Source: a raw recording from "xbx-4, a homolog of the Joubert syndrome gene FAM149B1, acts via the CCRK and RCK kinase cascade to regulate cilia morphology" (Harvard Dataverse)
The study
The authors filmed GFP-tagged XBX-4 in sensory cilia of live worms, wild type or mutant for dyf-18 (the worm CCRK kinase), and made kymographs and particle velocity measurements.

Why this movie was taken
It is one of many recordings covering amphid, phasmid and AWA cilia in the two genotypes. The deposit includes recordings filed as not moving or discarded, so particle movement should not be assumed. This one is a wild-type head at the amphid cilia. Grey is GFP::XBX-4 (488 nm), expressed from the xbx-4 promoter (promoter and tag order inferred from the file name). Dendrites and tissue autofluorescence may also appear. Single plane, 512 x 512 px, 0.133 µm per pixel (field about 68 µm); 235 frames, 0.301 s apart, 0 to 70.4 s. No stimulus is recorded; age, immobilisation and orientation are unknown. Lightly smoothed, fixed contrast with gamma 0.52, no bleach correction; the brightest spots may clip. The stack appears to have been motion-aligned, so shifting black borders and whole-image jumps or rotations can be artefacts.

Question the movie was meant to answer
Where is GFP::XBX-4 in wild-type amphid cilia, and does any of it move along them; if so, in which direction and how fast?

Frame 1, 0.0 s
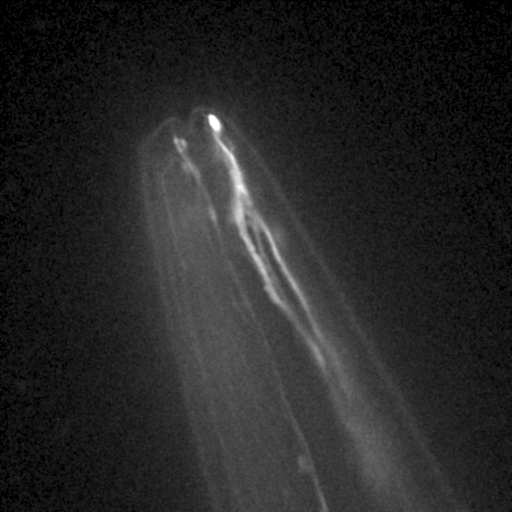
The amphid is a paired sense organ in the worm's head. Its neurons send dendrites forward to the nose, where each ends in a cilium, and many of these cilia lie bundled in a channel open to the outside. Cilia cannot make protein, so they depend on intraflagellar transport (IFT). In other work on these cilia, kinesin-II and OSM-3 carry trains tipward at about 0.75 µm/s in the middle segment, OSM-3 alone continues at about 1.2 µm/s distally, and dynein-2 brings them back at about 1.2 µm/s (PMC3112216). DYF-18 is a kinase that limits cilium length through DYF-5, and XBX-4 regulates DYF-18 (PMC9391949). The experiment asks whether XBX-4 rides these trains, moves otherwise, or stays put.

At this moment GFP::XBX-4 fills several dendrites, which merge about 12–13 µm behind the nose and end in an intense, clipped spot about 2 µm long. Amphid cilia are usually 7–8 µm long, and the bundle is slim over that distance before it broadens, so the slim stretch probably contains the cilia, with bases several micrometres nearer the nose than the fork; no marker confirms this. The terminal spot suggests accumulation at ciliary tips, though overlapping cilia could add brightness. A second, fainter process with patchy endings probably belongs to another sensory organ or the opposite amphid. One frame cannot distinguish moving from stationary protein.

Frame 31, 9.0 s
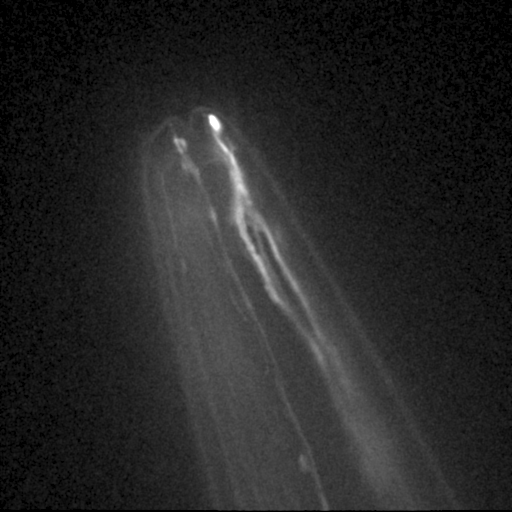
The amphid neurons carry some XBX-4 slowly toward the ciliary tips while most of it stays in a steady distribution. A faint patch, only about 5% brighter than its surroundings, appears about 7–8 µm behind the tip at 1.5 s, near the presumed ciliary bases, and has reached about 5 µm by 9.0 s. It advances at about 0.37 µm/s and does not turn back, while the uneven brightness behind it stays in place, so the whole head cannot have slid. A darker gap follows it.

This is half the published middle-segment speed. In other work on phasmid cilia, kinesin-II accelerates from about 0.1 to 0.35 µm/s across the transition zone at the ciliary base and moves faster beyond it (PMC11043347), so slow kinesin-II-led entry is a possible cause, but no motor is labelled here. Cilia tilted out of the focal plane would also make motion look slower.

The strong tip pool is clipped, so modest arrivals or departures there would go unseen. The strands dim by about 15%, which bleaching or a small focus shift explains as well as any loss of protein.

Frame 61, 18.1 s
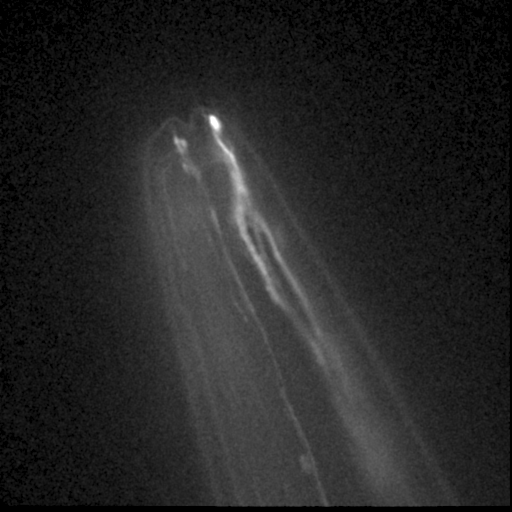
The amphid neurons send two more faint XBX-4 patches tipward along the proximal part of the presumed cilia. One moves from about 7.3 to 5.3 µm behind the tip and fades there by 14.7 s, at about 0.3 µm/s. The next appears about 7.2 µm behind the tip at 13.5 s and reaches about 5.7 µm by 18.1 s, at a similar speed. The same starting place, direction and pace, several seconds apart, suggest repeated entry of protein from the ciliary bases.

Most XBX-4 nevertheless stays in the terminal pool. Its brightest core shrinks while the dendrites and the second process also fade, so bleaching, perhaps with slight defocus, explains this better than XBX-4 leaving the tips.

The pattern is still informative. In other work, many IFT proteins pool strongly at the ciliary base; here no spot behind the slim stretch matches the tip. Tips are where trains are remodelled for the return trip, and in mammalian cells the CCRK-regulated kinase ICK (MRK) collects there (PMC3555793). XBX-4 may therefore act or be retained near the tips. The slow patches fade before reaching the pool, so they do not show how it is supplied.

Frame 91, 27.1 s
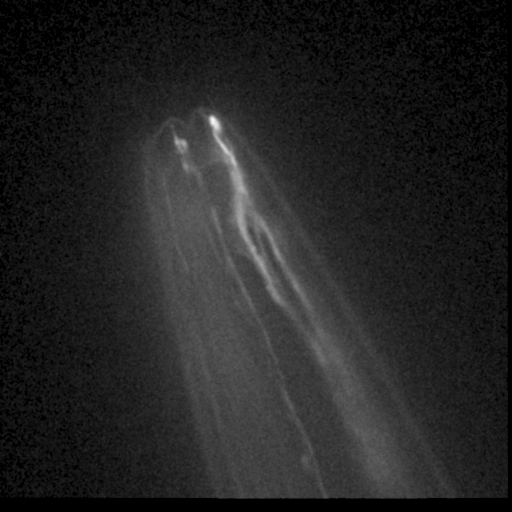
The amphid cilia still hold XBX-4 at their presumed tips after 27 s, and that persistence is informative. A small soluble protein diffusing at a few µm²/s (my assumption) would cross an 8 µm cilium in roughly 10–30 s and tend to even out. If the terminal spot is a true concentration rather than overlapping cilia, something must maintain it, probably binding at the tips or continued delivery. The worm channel OCR-2, for example, moves subdiffusively at ciliary tips in phasmid cilia (PMC9300729).

The faint XBX-4 patch already under way at 18 s continues tipward at about 0.33 µm/s, reaches about 4.4 µm behind the tip by 22.3 s, and leaves a darker gap behind it. No equally clear patch follows before about 27 s. The patch fades before the terminal pool, so delivery to the tips is not seen.

The tip pool dims by about a fifth while the bundle and dendrites dim by about an eighth. Preferential loss from the tips is possible, but faint neighbouring processes sharpen in places as the second process dims, so a small focus drift combined with bleaching is more likely. Behind the presumed bases, the uneven brightness stays in place and probably reflects overlapping neurites or settled protein.

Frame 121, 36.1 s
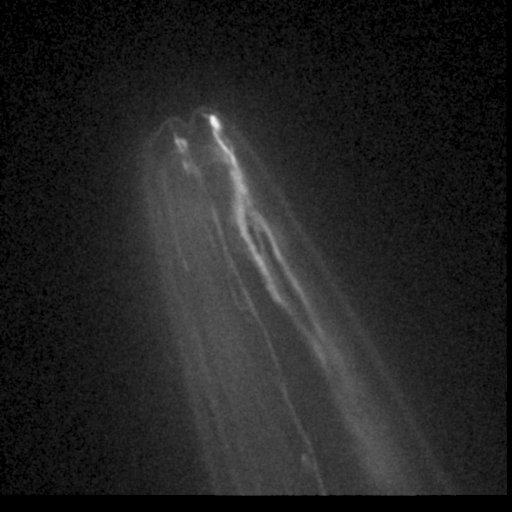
The amphid neurons move another XBX-4 patch tipward. It runs from about 7.0 to 4.8 µm behind the tip between 26.8 and 35.2 s, at about 0.27 µm/s, and a further patch enters near the presumed bases at about 34.3 s. The direction and pace match the earlier runs.

The tip pool also recovers briefly, brightening by about a fifth between 27 and 30 s and fading again by 36 s. The bundle and dendrites brighten together with it over many micrometres, so the sample probably passed through better focus; coordinated delivery to all these places is unlikely. This weakens the idea that protein was being lost from the tips. Faint neighbouring neurites and fine strands between the two main dendrites sharpen and blur as well.

The distribution also bears on function. Many Joubert proteins in other work form the transition zone, a gate just above the ciliary base. XBX-4 shows no discrete band near the presumed bases, it fills the dendrites, and some of it travels onward into the proximal cilia. That fits a protein that enters the cilium and gathers distally, perhaps with DYF-18-regulated machinery, better than a fixed gate component, but overlapping cilia could hide narrow bands.

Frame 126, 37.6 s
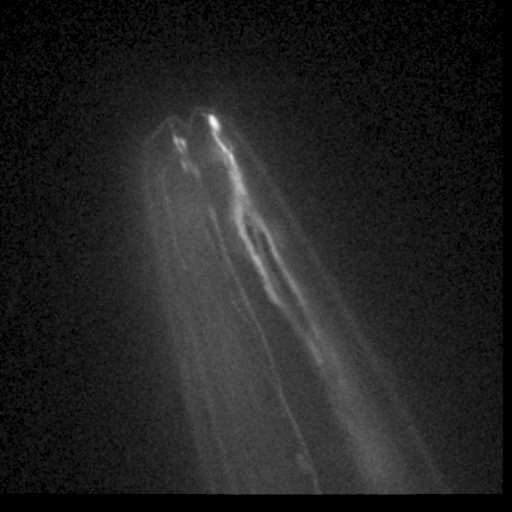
The amphid neurons carry a faint XBX-4 patch slowly tipward during this 1.5 s. The patch that entered near the presumed bases at about 34 s shifts from about 6.8 to 6.4 µm behind the tip, roughly 0.3 µm/s, while the tip pool and the uneven brightness behind it hold their places. A train at the published speeds would have advanced 1–2 µm, so this patch is clearly slower, and no distinct faster one is seen. Dim fast trains could still be lost against the bright pool.

The dendrites add a separate test. In other work, some ciliary membrane proteins travel to the cilium base by directed transport in dendrites (PMC9300729). Here XBX-4 looks mostly smooth along the dendrites and shows no moving packets, as expected of a largely soluble pool that could reach the base by diffusion, though this is inference. The small swelling beside the thin dendrite shifts with that dendrite as the whole head pivots slightly about the nose, by worm movement or alignment, so it is not cargo in transit.

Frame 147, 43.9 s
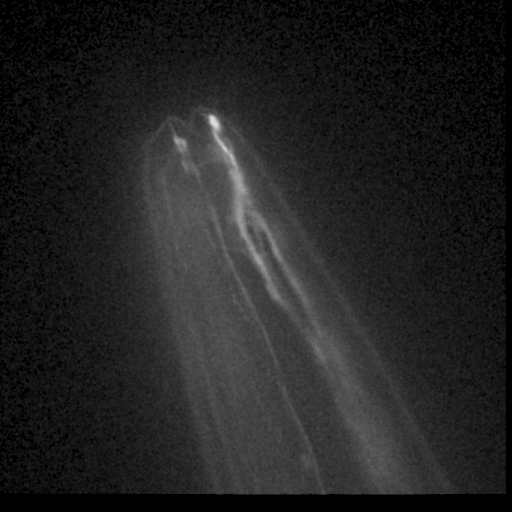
The amphid neurons keep XBX-4 concentrated at the presumed ciliary tips while the slow patch followed since 34 s completes its visible run. It moves from about 6.4 to 5 µm behind the tip by 40.9 s, averaging about 0.38 µm/s over the whole run, and then fades into the bundle. No patch returns toward the dendrites.

The abrupt dimming partway along one main dendrite stays in place, so it is more likely a bend out of the focal plane or a change in dendrite width than an advancing front of protein. The patches ending the second process blur together as a faint curled neurite beside the thin dendrite becomes clearer, which again points to focus change.

The place where the travelling patches appear supports the position of the ciliary bases. The patches first become visible about 7–7.5 µm behind the tip, just where the slim distal bundle gives way to a broader stretch, as expected where slender cilia join thicker dendrite endings. XBX-4 is fairly bright in that stretch, so some enrichment at the bases is possible, though larger dendrite volume and overlap could produce it.

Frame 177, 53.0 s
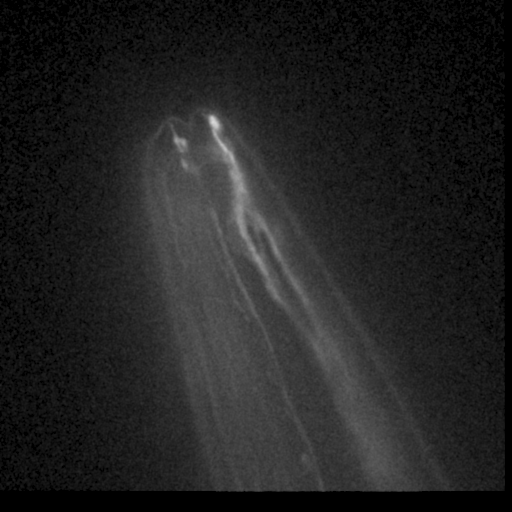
The amphid neurons keep XBX-4 in the same distal pool after 53 s. No patch moves clearly along the bundle between about 44 and 51 s, but a new one appears near the presumed bases at about 51.5 s and has reached about 6.3 µm behind the tip by 53.0 s, heading tipward like the earlier ones. The slow traffic is therefore intermittent, or some patches are too dim to see.

The tip pool dims and no longer clips, while the bundle and dendrites also fade, so bleaching or focus remains a better explanation than protein leaving the tips.

The second process gives a useful contrast. Its two terminal patches, about 3 µm apart, become distinct again in nearly their earlier places as the dendrite just behind them fades. They are therefore probably stable sites passing through focus, not cargo. A thin extension runs from the front patch toward the nose, so this patch could be a dendrite ending or ciliary base with a short cilium beyond it. If so, XBX-4 would not be strongest at the tip in every ciliated neuron, but no marker identifies this cell.

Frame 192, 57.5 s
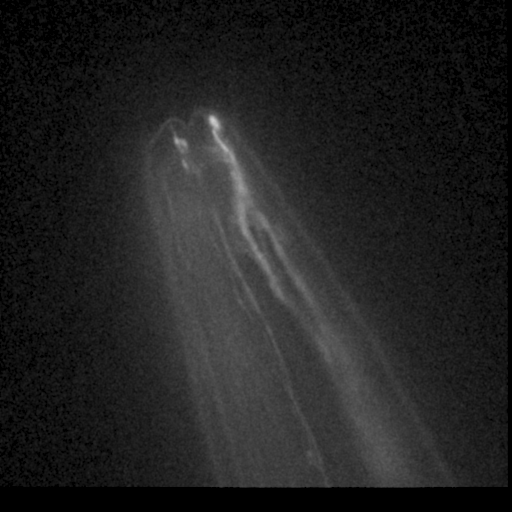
The amphid neurons move an XBX-4 patch tipward over these 4.5 s. It advances from about 6.3 to 4.7 µm behind the tip, about 0.36 µm/s over its run, while the tip pool and both patches of the second process hold their places. A train at published speeds could have advanced 3–5 µm, so this traffic is markedly slower. No fast bright train is seen, but dim ones could pass through the pool.

Farther from the nose, the two main dendrites dim further and blend into a broad, hazy band that keeps its form from moment to moment. The dendrites probably leave the focal plane there on their way to cell bodies outside the field, so the haze does not show that XBX-4 is depleted in the proximal dendrites.

A faint strand meeting the bundle about 5 µm behind the tip looks slightly clearer, probably through focus. It could belong to a cilium outside the channel, such as a wing-type amphid cilium, but could equally be a neighbouring neurite.

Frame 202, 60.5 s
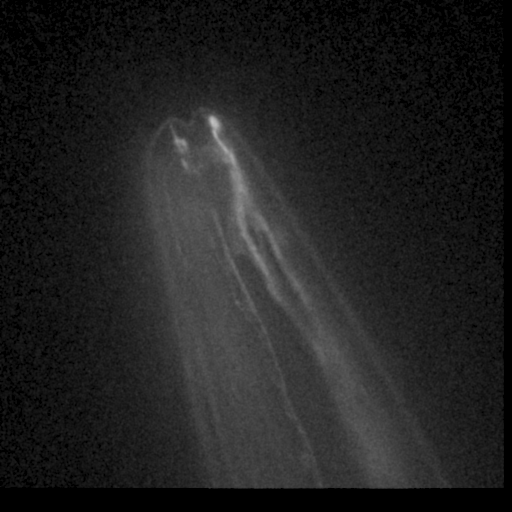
The amphid neurons keep XBX-4 pooled at the presumed ciliary tips for another 3 s, and a new faint patch appears near the presumed bases. It is about 7.2 µm behind the tip at 58.7 s and about 6.8 µm by 60.5 s, too short a run to judge alone but in the same direction as the earlier ones. The dendrites swing sideways by up to about 1 µm far from the nose while the tips stay put, so the pivot comes from the worm or the alignment, and it cannot account for motion along the bundle. The curled neurite beside the thin dendrite sharpens as that dendrite's swelling fades, probably through tilt or focus.

In the second process, the extension from the front patch shows clearly as a line about 2 µm long reaching the nose surface. This strengthens the idea of a dendrite ending with a short cilium beyond it, perhaps from a labial or cephalic neuron.

The strand I suggested might be a wing-type cilium now appears to arc from the bundle toward the second process's rear patch. It could instead be tissue around the mouth, and its modest brightness cannot distinguish XBX-4 from autofluorescence.

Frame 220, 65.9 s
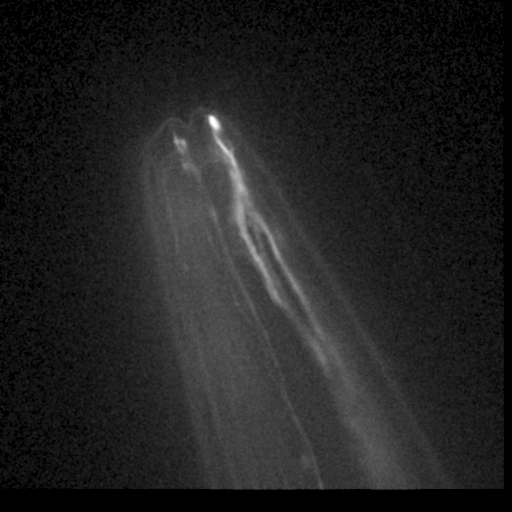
The amphid neurons complete another slow XBX-4 run and then come back into sharper view. The patch that entered near the presumed bases at 58.7 s reaches about 5.5 µm behind the tip by 64.1 s, at about 0.35 µm/s. Between about 65.3 and 65.9 s the tip pool then brightens sharply, clipping again, while the bundle and both main dendrites brighten and sharpen along more than 20 µm. In that time a train at published speeds would cover less than 1 µm, and these patches far less, so a delivery wave cannot explain it; the sample probably shifted into better focus. Bleaching cannot reverse, so much of the tip dimming noted earlier was probably defocus, and the neurons had not lost that tip protein.

The sharper view shows a slim distal stretch joining a broader one about 7–8 µm behind the tip, which supports that position for the ciliary bases. The main dendrite that dimmed partway can now be followed farther back, supporting a bend out of focus.

The thin dendrite again reaches the second process's rear patch, so the two probably belong to one neuron or bundle, while the front extension fades.

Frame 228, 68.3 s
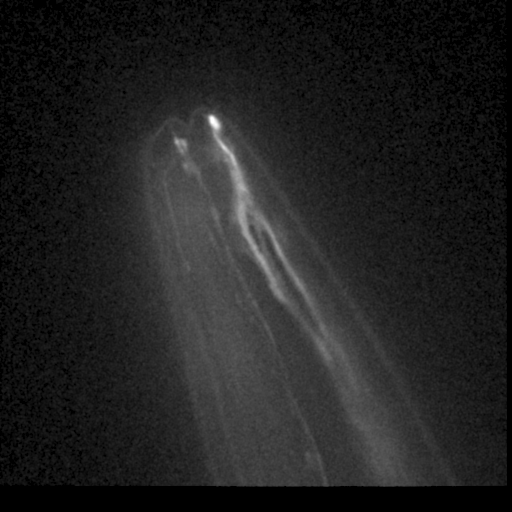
The amphid neurons keep XBX-4 in the same tip pool and uneven bundle for another 2.4 s. A faint patch in the proximal part of the presumed cilia shifts from about 5.6 to 4.7 µm behind the tip, tipward at about 0.4 µm/s, but the recent focus change makes this run less certain than earlier ones. A train at published speeds would advance about 1.7–2.9 µm, and no patch is seen moving that fast. The tip pool dims only slightly and stays bright after its earlier recovery, consistent with retained protein and a small focus change.

The two main dendrites draw to within about 1.5 µm of each other a little over 30 µm behind the tip before fading into the haze. In other work, amphid dendrites run to the nose as one fascicle, so these are probably members of a single bundle that part for a stretch, although they could simply overlap at different depths.

The thin dendrite fades partway along while a neurite on its far side becomes clearer, with the head pivoting slightly. Tilt or focus probably explains this exchange, since no XBX-4 front passes along either one.

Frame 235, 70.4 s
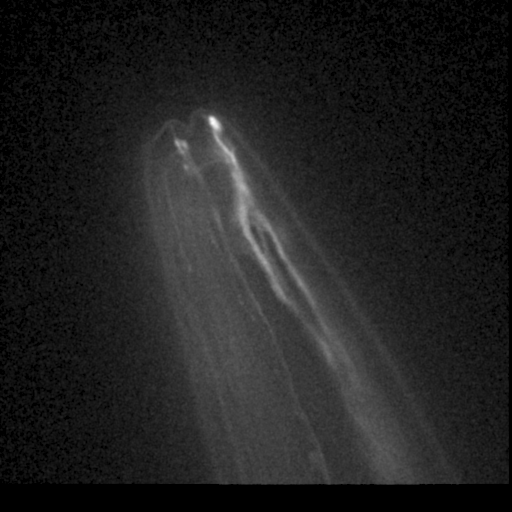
The amphid neurons end the recording with XBX-4 distributed much as it began: concentrated at the presumed ciliary tips, continuous through the bundle and spread along the dendrites. The faint patch seen since 66 s drifts on from about 4.7 to 3.3 µm behind the tip. The tip pool fades by about 15% and the dendrites by about 25% over roughly a second, together, so the sample probably slips out of its best focus again.

The faint arc between the bundle and the second process's rear patch becomes clear again along its whole length, without visibly growing from either end. It is therefore probably a fixed structure entering focus, such as tissue around the mouth or a neurite, and not an XBX-4 stream.

Over 70 s, the neurons show a maintained distal pool together with slow tipward traffic in the proximal cilia: at least seven faint patches moving at 0.27–0.38 µm/s. I saw no return traffic and no motion at full IFT speed. The patches are lost before the pool, so binding at the tips, balanced delivery and diffusion with capture all remain possible; photobleaching only the tips would test whether the pool exchanges.

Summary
Amphid neurons make ciliary proteins in their cell bodies and send them along dendrites to cilia at the nose, where, in other work, IFT motors carry cargo to the tips and back. Throughout 0–70.4 s, GFP::XBX-4 stays concentrated in a spot about 2 µm long at the presumed ciliary tips. It is continuous through the bundle behind them and spread along the dendrites. A slim distal stretch broadens about 7–8 µm behind the tip, probably near the ciliary bases, with no comparably bright pool there.

Against this steady background, faint XBX-4 patches start near the presumed bases and move slowly tipward, fading about 4.5–5.5 µm behind the tip. At least seven do so, often 6–8 s apart, with none clear between about 41 and 51 s.

The tip pool dims overall to about 65 s, but brightens briefly at about 30 s and abruptly at 65.3–65.9 s, each time together with the bundle and dendrites, and fades again after 68 s. Focus therefore explains much of the dimming, with bleaching probably contributing. The head also pivots slightly.

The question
Location is fairly clear: XBX-4 is brightest at the presumed ciliary tips, and also present along the bundle and in dendrites. Without a base or tip marker, and with several cilia overlapping, the exact compartments remain inferred.

Some of it does move. In the stretch from about 7.5 to 4.5 µm behind the tip, patches about 5% brighter than their surroundings travel tipward at 0.27–0.38 µm/s, most clearly at 1.5–10.5, 7.5–14.7, 13.5–22.3, 26.8–35.2, 34.3–40.9, 51.5–57.5 and 58.7–64.1 s. A fainter one may move at 66–70 s. No return movement is seen, nor any along the dendrites. The speed is about half that of middle-segment trains in other work (0.75–0.79 µm/s, PMC3112216); tilt of the cilia would lower it. Recurrent faster patches brighter than about 10% of the bundle would probably have shown, but dimmer ones, and any in the clipped tip pool, cannot be excluded.

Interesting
1. XBX-4 moves tipward at a slow, nearly constant pace over 2–3 µm. Kinesin-II in phasmid cilia covers the transition zone at 0.1–0.35 µm/s and is faster beyond (PMC11043347), so XBX-4 might mark slow entry, or move separately from ordinary trains. I am confident of the motion and direction, not of the motor. Film XBX-4 with an IFT marker, and in kinesin-II, *osm-3* and *dyf-18* mutants.

2. The neurons keep XBX-4 brightest distally, without an equal basal pool. This could mean capture at the tips, perhaps where trains are remodelled. I am moderately confident of the enrichment, less so of its cause, because overlap and clipping contribute, and the moving patches fade before the pool. Label single cilia with tip and transition-zone markers, and photobleach only the tips.

3. A second process has two stable patches about 3 µm apart, with a thin extension reaching the nose from the front one at 60.5 s. It may be another ciliated neuron whose XBX-4 is strongest near the ciliary base, suggesting cell-type differences. Confidence is low, since the opposite amphid is possible. Neuron-specific and basal-body markers with z-stacks would test it.

4. XBX-4 fills the dendrites mostly smoothly, without visible travelling packets. A soluble pool may supply the cilia by diffusion, although overexpression could saturate ciliary entry. Confidence is low to moderate. Endogenous tagging and dendritic photobleaching would help.

